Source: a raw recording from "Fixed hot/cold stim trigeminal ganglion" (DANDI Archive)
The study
Larval zebrafish are imaged by two-photon microscopy while flowing water is warmed and cooled in a fixed sequence, to ask how neurons of the trigeminal ganglion (somatosensory neurons of the head) respond; the archive also names the lateral hypothalamus.

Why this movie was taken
One of many recordings, several planes per fish, each with its own run. This is fish 45, plane 0, 6 days old, nac -/-; Elavl3-H2B:GCaMP6s. The indicator is in neuronal nuclei and brightens as calcium rises. The file name says 'vglut', possibly a second label. The plane is aimed at the trigeminal ganglion but may include neighbouring brain and ganglia; nothing is labelled. Single panel, 0.434 µm pixels (field about 167 µm), 0-1073 s, 198 frames, each averaging 5.4 s, so faster events are blurred. Contrast is fixed; motion and bleaching are uncorrected, and shifts sideways or in depth can mimic activity. Water: 24 °C at start; 18.6 at 79 s; 25.0 at 116 s; 30.2 at 165-178 s; 28.6 at 196 s; 33.3 at 228 s; about 32 at 250-310 s; about 18 at 418-500 s; about 25 at 546-626 s; about 32 at 664-732 s; 24.3 at 869 s; about 18 at 925-972 s; 28.4 at 1023 s; 25.4 at 1053 s; 31.0 at the end.

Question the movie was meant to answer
Does nuclear fluorescence change with water temperature, and if so in which cells and when?

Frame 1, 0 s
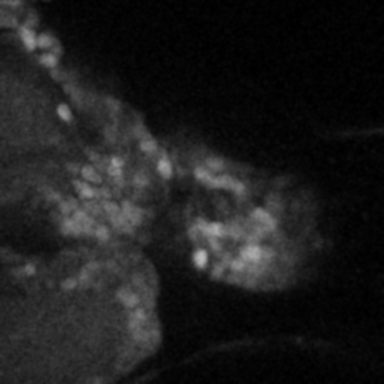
The compact cluster of nuclei set apart from the brain by a dark gap is probably the trigeminal ganglion, although nothing labels it and another cranial ganglion is possible. The nuclei on the other side of the gap probably belong to brain neurons, packed in groups and along the edge of dimmer regions that are likely rich in neuropil.

Trigeminal neurons send one axon branch into the skin of the head and another into the hindbrain. In larval zebrafish, TRP channels such as TRPV1 help some of them detect heat; cold detection is less well understood. Warming or cooling that depolarises a neuron makes it spike, calcium enters through voltage-gated channels, and some reaches the nucleus, where H2B-GCaMP6s brightens and then fades over seconds. The water sequence therefore tests which neurons follow warming, cooling or steady temperature, and whether brain cells respond too.

At 24 °C, before any change, the neurons already differ: one nucleus at the ganglion's brain-facing margin is among the brightest, several deeper ones are bright, and others are dim. That could reflect resting calcium, but also unequal indicator expression or depth, so this frame serves as a baseline and cannot identify active cells.

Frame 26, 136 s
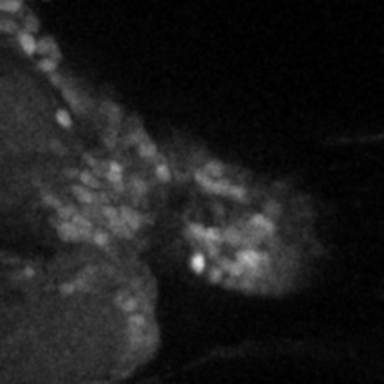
Cooling recruits a scattered subset of neurons, while most of the ganglion does not respond. Two nuclei in the cluster far along the brain's outer edge brighten from about 54-60 s, roughly double by 82 s, just after the 18.6 °C minimum, and are back near baseline by 109-114 s as the water returns to 25 °C. An edge neuron nearer the ganglion follows the same course: it is clearly up by 71 s, about three times its baseline at 76-82 s, and dark again by 98 s. Nuclei at the ganglion's outer end also brighten and fade around 71-87 s, so probable sensory neurons respond along with edge cells whose identity is unknown. In the ganglion's outer rim, the outer end of an elongated profile flares at 60 s and has mostly faded by 71 s, too brief to tell a cooling response from spontaneous firing.

The margin neuron, bright from the start, climbs by nearly half to a peak at 87 s, then settles about a quarter above its starting level and is still there at 136 s. Indicator decay over seconds is unlikely to explain this alone, so it probably keeps firing, and cold is not its only drive.

Tissue drift is small here, and close neighbours do not brighten in parallel. One cooling step cannot exclude spontaneous activity.

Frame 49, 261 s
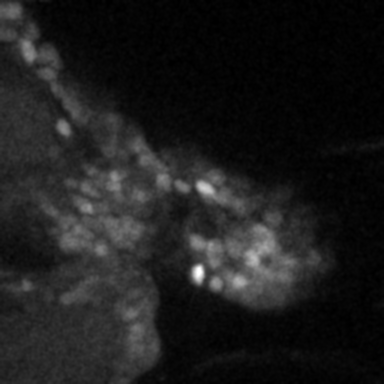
Warming does not hold the ganglion's calcium up, but it is accompanied by brief collective bursts. A group of deep ganglion nuclei flares at 185-191 s, with the water near 29-30 °C, and much the same nuclei flare again at 261 s near 32 °C; each time the ganglion as a whole brightens by about a fifth and then falls back within seconds. A nucleus between brain and ganglion appears in the same frames. The neighbouring brain changes by only a few per cent and keeps its outlines, so synchronous firing fits better than a shift in depth, although a movement of the fish could be the trigger rather than heat itself.

A neuron on the ganglion's outer rim rises with the first burst, sags by 212 s, then climbs steadily to about twice its early level by 245-261 s in warm water. Slow drift of the tissue may contribute, because some deep nuclei lose resting brightness over the same minute, so the rim neuron is only a candidate heat responder.

The margin neuron is at its brightest at 212-251 s and begins to dim by 256-261 s. That weakens my earlier idea that it senses temperature change; sustained firing, slow calcium clearance or focus fit as well. The far brain-edge pair is dimmer in warmth than at the start, as a cold-preferring cell would be.

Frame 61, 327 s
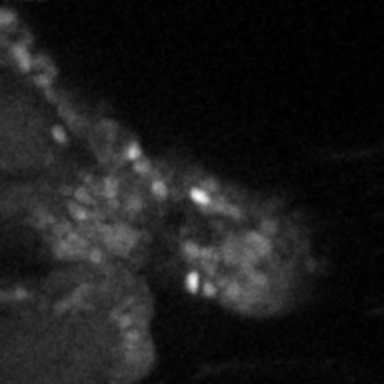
Steady warmth near 32 °C does not recruit the ganglion lastingly, though its deep nuclei burst again: the group that flared at 191 and 261 s flares weakly at 283 s and strongly at 305 s, each time for a single frame, while the nearby brain hardly changes. Such repeats suggest a small synchronous group rather than random flicker; warmth or a movement could drive it.

The clearest new lasting change is in the edge neuron near the ganglion that also answered the first cooling step. It is dim through 272 s, doubles by 283 s, stays raised with a dip at 310 s, and climbs to its highest level at 327 s as the water leaves its plateau and eases to about 31 °C. The first rise comes in steady warmth, so spontaneous or delayed warm activity is possible; the second could be a response to slight cooling.

The outer-rim neuron keeps brightening, by about a third over this minute, whether or not the nucleus between brain and ganglion is in view. That favours sustained activity over focus. The margin neuron instead keeps fading, to roughly 30% below its peak and close to its starting level, either from falling calcium or because the slow tissue drift carries it out of focus.

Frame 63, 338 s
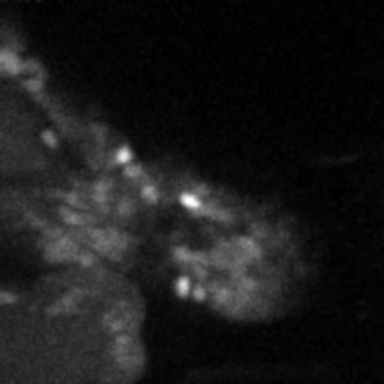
The brain-edge neuron near the ganglion is gaining calcium as the water cools: it brightens by about a third between 327 and 338 s, while the water falls from about 31 to 30 °C and the two nuclei next to it along the edge stay almost level. It also brightened in the first cooling step, so falling temperature is now a better explanation than the warm plateau, even though the water is still warm; spontaneous firing remains possible.

The ganglion shows no collective response. Its outer-rim neuron stays bright or brightens slightly, so leaving the plateau has not switched it off. The margin neuron changes no more than its frame-to-frame variation. Brain and ganglion shift together by about 4-5 µm over these 11 s, probably with some depth change or motion blur, so small dimmings in the deep nuclei cannot be read as reduced firing.

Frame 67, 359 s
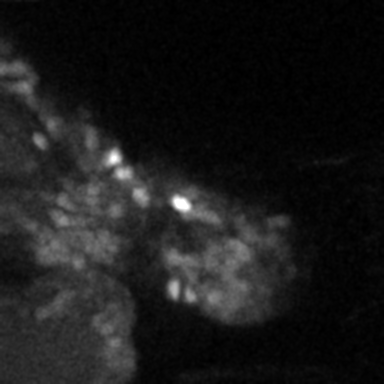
A second neuron on the brain's outer edge joins the active one beside it as the water cools from about 30 to 27 °C. The nearer of that neuron's two neighbours creeps up through 349 s, then rises by about a third between 354 and 359 s, while the farther neighbour changes little. Nuclei at the ganglion's outer end appear at the same time. A depth shift could reveal them, but outer-end nuclei also brightened during the first cooling step, and other brain and ganglion nuclei keep their outlines, so recruitment by cooling is more likely.

The original edge neuron is still rising slightly, which fits a drive from falling temperature better than a brief warm response. The ganglion's outer-rim neuron also stays bright. Its margin neuron keeps dimming while its small neighbour stays steady, so calcium may be falling, though focus remains a concern. A brain nucleus that stands out at 349 s fades by 359 s while its neighbours do not change, probably a brief transient.

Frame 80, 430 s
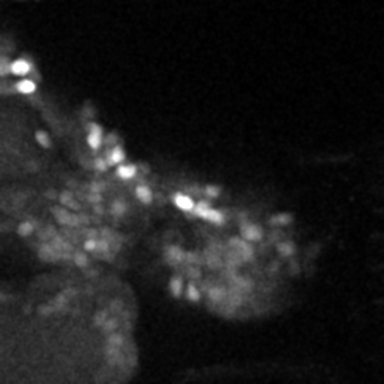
Cooling raises calcium in a subset of neurons, most clearly in the same far brain-edge pair that brightened in the first cold step. Both nuclei brighten slightly by 365-370 s, pass half their rise by about 392 s near 21 °C, and are close to maximal at 419-430 s in 18 °C water, four to five times their warm level, while an isolated nucleus nearby gains only about a tenth. This repeat strengthens their cold preference; because they rise before the plateau, falling temperature may drive them as well as cold itself.

Closer to the ganglion, another edge profile, perhaps two nuclei, peaks at about 409 s and has already lost a quarter of its brightness by 430 s, so it follows cooling more than cold. The first two edge neurons stay raised.

In the ganglion, the elongated profile beside the outer-rim neuron brightens from 409 s and another neighbour flashes at 376-381 s. Several outer-end nuclei brighten between 365 and 430 s, one already declining by 430 s; some also rose in the first cooling step, so they are probably cold-recruited sensory neurons rather than products of a depth change. Two brain nuclei flash at 419-430 s. The margin neuron is dimmer despite the cold, weakening its earlier apparent cold response.

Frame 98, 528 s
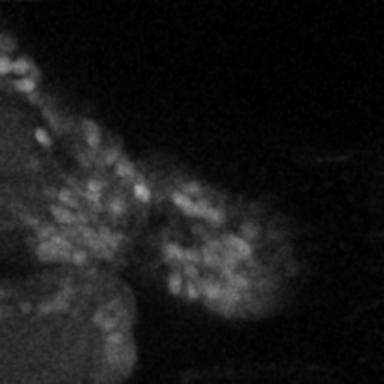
Rewarming ends activity in the cold-recruited neurons. The far brain-edge pair stays bright through the 18 °C plateau, loses more than half its raised signal between 507 and 517 s as the water passes 20 °C, and is near baseline by 528 s at about 22 °C. This second fall on rewarming, after such a long response, supports sustained cold signalling rather than a response only to falling temperature.

The edge neurons closer to the ganglion instead fade gradually from 430 to 496 s in steady cold, suggesting adaptation or a response weighted toward cooling. The one nearest the far pair brightens again briefly at 507-517 s, as rewarming starts.

In the ganglion's outer-rim cluster, neurons peak at different times: the rim neuron early, the outer end of its elongated neighbour at 463-496 s, two adjacent nuclei around 474-485 s, and one farther out at 496-501 s. All are dim by 528 s. Such staggering suggests separate firing episodes, and the rim neuron's fall argues against my high-resting-fluorescence idea.

Other outer-end nuclei also decline gradually through the steady cold, to about a third of their peak by 496 s, before disappearing on rewarming. So their loss is adaptation more than a sudden change of depth.

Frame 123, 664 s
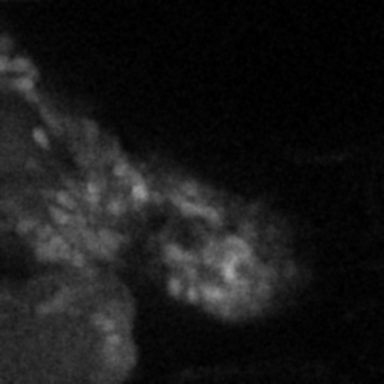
Near 25 °C the ganglion stays mostly quiet, and its deep nuclei burst again as the water reaches about 31.5 °C at 664 s. From 550 to 643 s the outer-rim cluster and the far brain-edge pair stay low, so neutral water neither sustains nor restarts their cold response. One edge neuron near the ganglion does recover partly, brightening by about a third around 570-610 s, and it dims again as the water warms after 637 s; the neuron beside it dims then too, so warming may suppress them.

The central deep nuclei that stand out at 664 s match those that flared at 185-191, 261, 283 and 305 s, all in water above about 29 °C. The neighbouring brain keeps its brightness and outlines, so a depth change is a weak explanation and my earlier reading of these flashes as mostly depth was probably wrong. A small heat-responsive group, perhaps using TRP channels, is possible, but so is movement-related activity: larvae find 31.5 °C only mildly aversive, with noxious-heat tests run near 37.5 °C (PMC12633415), so warmth could act by making the fish move.

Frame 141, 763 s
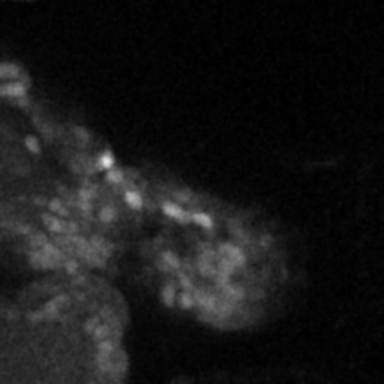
In warm water the ganglion's deep nuclei fire as a group twice more. The burst seen at 664 s peaks at 670 s and is gone by 675 s; a second, at 735-741 s at the very end of the plateau, more than doubles the brightest deep nucleus and has mostly faded by 746 s. The brain alongside changes by under 2%, and the same nuclei took part in earlier warm bursts, so calcium entry is more likely than depth change. Bursts this brief within long steady warmth suggest intermittent firing, possibly tied to movement, rather than a graded report of temperature. Nuclei between brain and ganglion brighten with the second burst.

Other neurons change as the warm plateau ends. In the ganglion's outer-rim cluster, the outer end of the elongated profile brightens by 714-730 s, while the water is still near 32 °C; its brain-side part follows and is clearly brighter at 757-763 s, so this is probably two neurons. On the brain's outer edge, the neuron that rose when the water last fell from 32 °C starts up at 735-746 s and is the brightest edge cell at 763 s, after a fall to only about 30 °C, while its neighbours toward the ganglion change less. That repeat favours falling temperature as its drive. The far cold-recruited pair shows no clear rise yet, fitting its preference for colder water.

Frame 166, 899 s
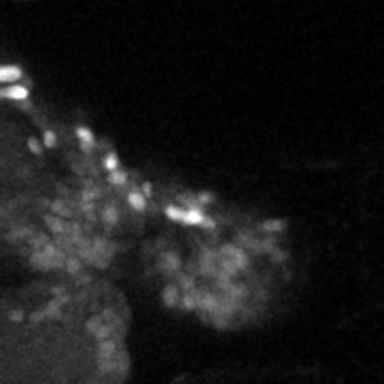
A third cooling recruits the far brain-edge pair again, which makes chance activity an unlikely explanation for its cold preference. Both nuclei climb from about 780 s, are roughly a third to half way up by 812-817 s as the water falls to 25.5 °C, hold there while it lingers near 24-25 °C, and then become very bright by 899 s as it drops below 22 °C. At a similar 25 °C after rewarming the pair was dim, so recent cooling probably matters as well as absolute temperature.

The edge neuron nearer the ganglion follows the cooling rate more closely: it peaks at 779 s, fades by 855-866 s while the water is almost steady, and rises again from 877 s when rapid cooling resumes. The next edge profile toward the far pair climbs more steadily from about 790 s, and a nucleus beside the isolated one flashes at 833 and 888 s.

In the ganglion's outer-rim cluster, the brain-side neuron peaks at 801 s and dims by 855 s. Others flash around 844-850 and 877 s, and a nucleus in the middle of the row brightens at 877 s and dominates by 899 s. Outer-end nuclei stay raised from about 790 s. The deep ganglion is largely unchanged, so cooling probably engages a small peripheral subset. Two brain nuclei flash at 801-806 s. Slight depth drift continues but cannot easily explain such selective rises.

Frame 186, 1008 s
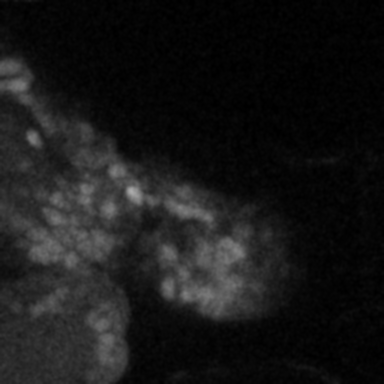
Rewarming shuts off the far pair's cold-driven activity for a third time. The pair stays very bright through the 18 °C plateau, begins to fade by 986 s, is at half strength or less by 997 s and near baseline by 1002-1008 s as the water reaches 27-28 °C, which strengthens the case for sustained cold signalling.

Edge neurons closer to the ganglion behave differently. The edge profile nearest the far pair peaks at about 931 s and falls by half before 975 s, and the bright neuron beside it holds to about 959 s and then loses a third by 975 s, both while the water is still near 18 °C; they therefore adapt in steady cold. The next neuron toward the ganglion is moderately raised and halves on rewarming. A small nucleus nearer the ganglion flashes at 910 and 931 s.

The ganglion's rim neurons again take turns. The middle neuron dips at about 910-915 s, surges at 926-937 s and falls by 953 s; a skin-side neighbour is bright at 920 and again at 953-964 s, and one farther out peaks at 975 s. This repeat of the second cold period's staggering suggests cold triggers separate bouts or acts through different thresholds and adaptation rates. A rim nucleus flashes alone at 997 s, early in rewarming.

The other outer-end nuclei decline from about 910-950 s in steady cold, so adaptation explains most of their loss, although the tissue also shifts by about 2 µm on rewarming.

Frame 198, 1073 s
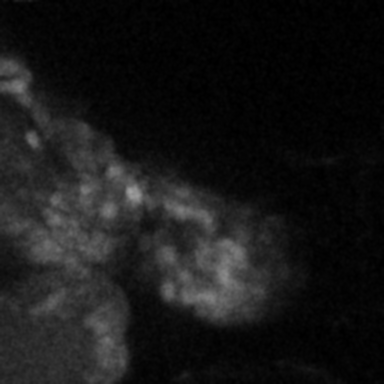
The final temperature swing triggers brief, separate responses rather than lasting activation of the ganglion. The small neuron between brain and ganglion brightens by 1013-1019 s, peaks at 1024-1029 s near 28 °C and has nearly gone by 1051 s as the water dips to about 25 °C, while its neighbours hold steady. That selectivity suggests a calcium transient. However, it stays dark at 31 °C, so warmth alone does not explain it.

Cooling to 25 °C engages edge neurons again. One toward the far pair peaks at 1046 s and fades by 1073 s, the far pair itself rises by about 40% by 1051 s and falls again, and an edge neuron nearer the ganglion follows the same course. The pair's small rise shows that mild cooling from 28 °C can move it, with colder water needed for its full response.

At 1051 s the deep ganglion nuclei burst together and most fade within 11 s. They are the same group that burst in warm water, but here the water is near its 25 °C dip, so heat is not required. Several brain nuclei flare too, some lasting to 1057 s, while their neighbours keep their shape. A shared burst, perhaps around a movement, is more likely than a depth shift. Two outer-rim neurons join at 1051 s and one peaks only at 1062 s, favouring activity of its own.

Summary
Trigeminal neurons carry signals from head skin to the hindbrain. A temperature change that depolarises them lets calcium enter, and H2B-GCaMP6s reports the part that reaches the nucleus. Here a small set of neurons carried the cold signal. Two nuclei on the far brain edge brightened in all three cold periods: at 54-109 s, from about 370 to 517 s, and from about 780 s, fully by 899 s, until 1002 s. An edge neuron nearer the ganglion rose each time the water cooled markedly, even from 32 °C, and faded in steady cold; others joined at 354-430 s. Nuclei at the ganglion's outer end and rim brightened during cooling too, the rim cells one after another at 376-501 s and 877-975 s. One rim neuron stayed bright from warmth into cold (240-500 s). The margin neuron was brightest at 212-251 s and faded from about 256 s. Warmth produced no lasting response, but one group of deep ganglion nuclei burst together at 185-191, 261, 283, 305, 664-670 and 735-741 s, always above about 29 °C, and once near 25 °C at 1051 s.

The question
Largely yes for cold. The far brain-edge pair is dim at 327 s in warmth, very bright at 430 s near 18 °C, and dim again at 763 and 1073 s; three repeats make chance or drift unlikely. Outer-end neurons of the presumed trigeminal ganglion and the nearer edge neuron also repeat, while rim timing varies. For warmth the answer is weaker: the deep bursts recur mainly in warm water, involve the same nuclei and leave the nearby brain almost unchanged, so they are probably activity, but the burst at 1051 s shows heat is not essential and movement was not recorded. Similar brief warm-phase bursts occur in other planes of this fish and in another fish. The movie cannot confirm which cells are trigeminal, exclude weak responses, or separate temperature from flow or movement.

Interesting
1. Cold and cooling may be carried by different cells. The far pair stays bright throughout steady cold, while the nearer edge neuron peaks at 779 s, fades while the water is nearly steady, and returns when cooling resumes at 877 s. The far pair is also brighter at 25 °C after warmth than after cold, so history matters. I am moderately confident. Steps of different depth and speed, with volumetric imaging, would test it, and anatomical labels would show whether these are brain or sensory neurons.

2. Deep ganglion nuclei burst together, mostly in warmth. They could be heat-sensitive, or mechanosensory cells driven by swimming that warmth provokes; confidence that the bursts are real activity is moderate, and in their cause low. Recording tail movement, or paralysing the fish, would separate these, and a lateral-line marker would show whether they are trigeminal.

3. Rim neurons take turns during cold. Cold-sensitive cells may have different thresholds, or fire in spontaneous bouts; confidence is low to moderate. Repeating identical steps would show whether the order is fixed, and TRP-channel reporters or photoconversion of active cells could identify them.

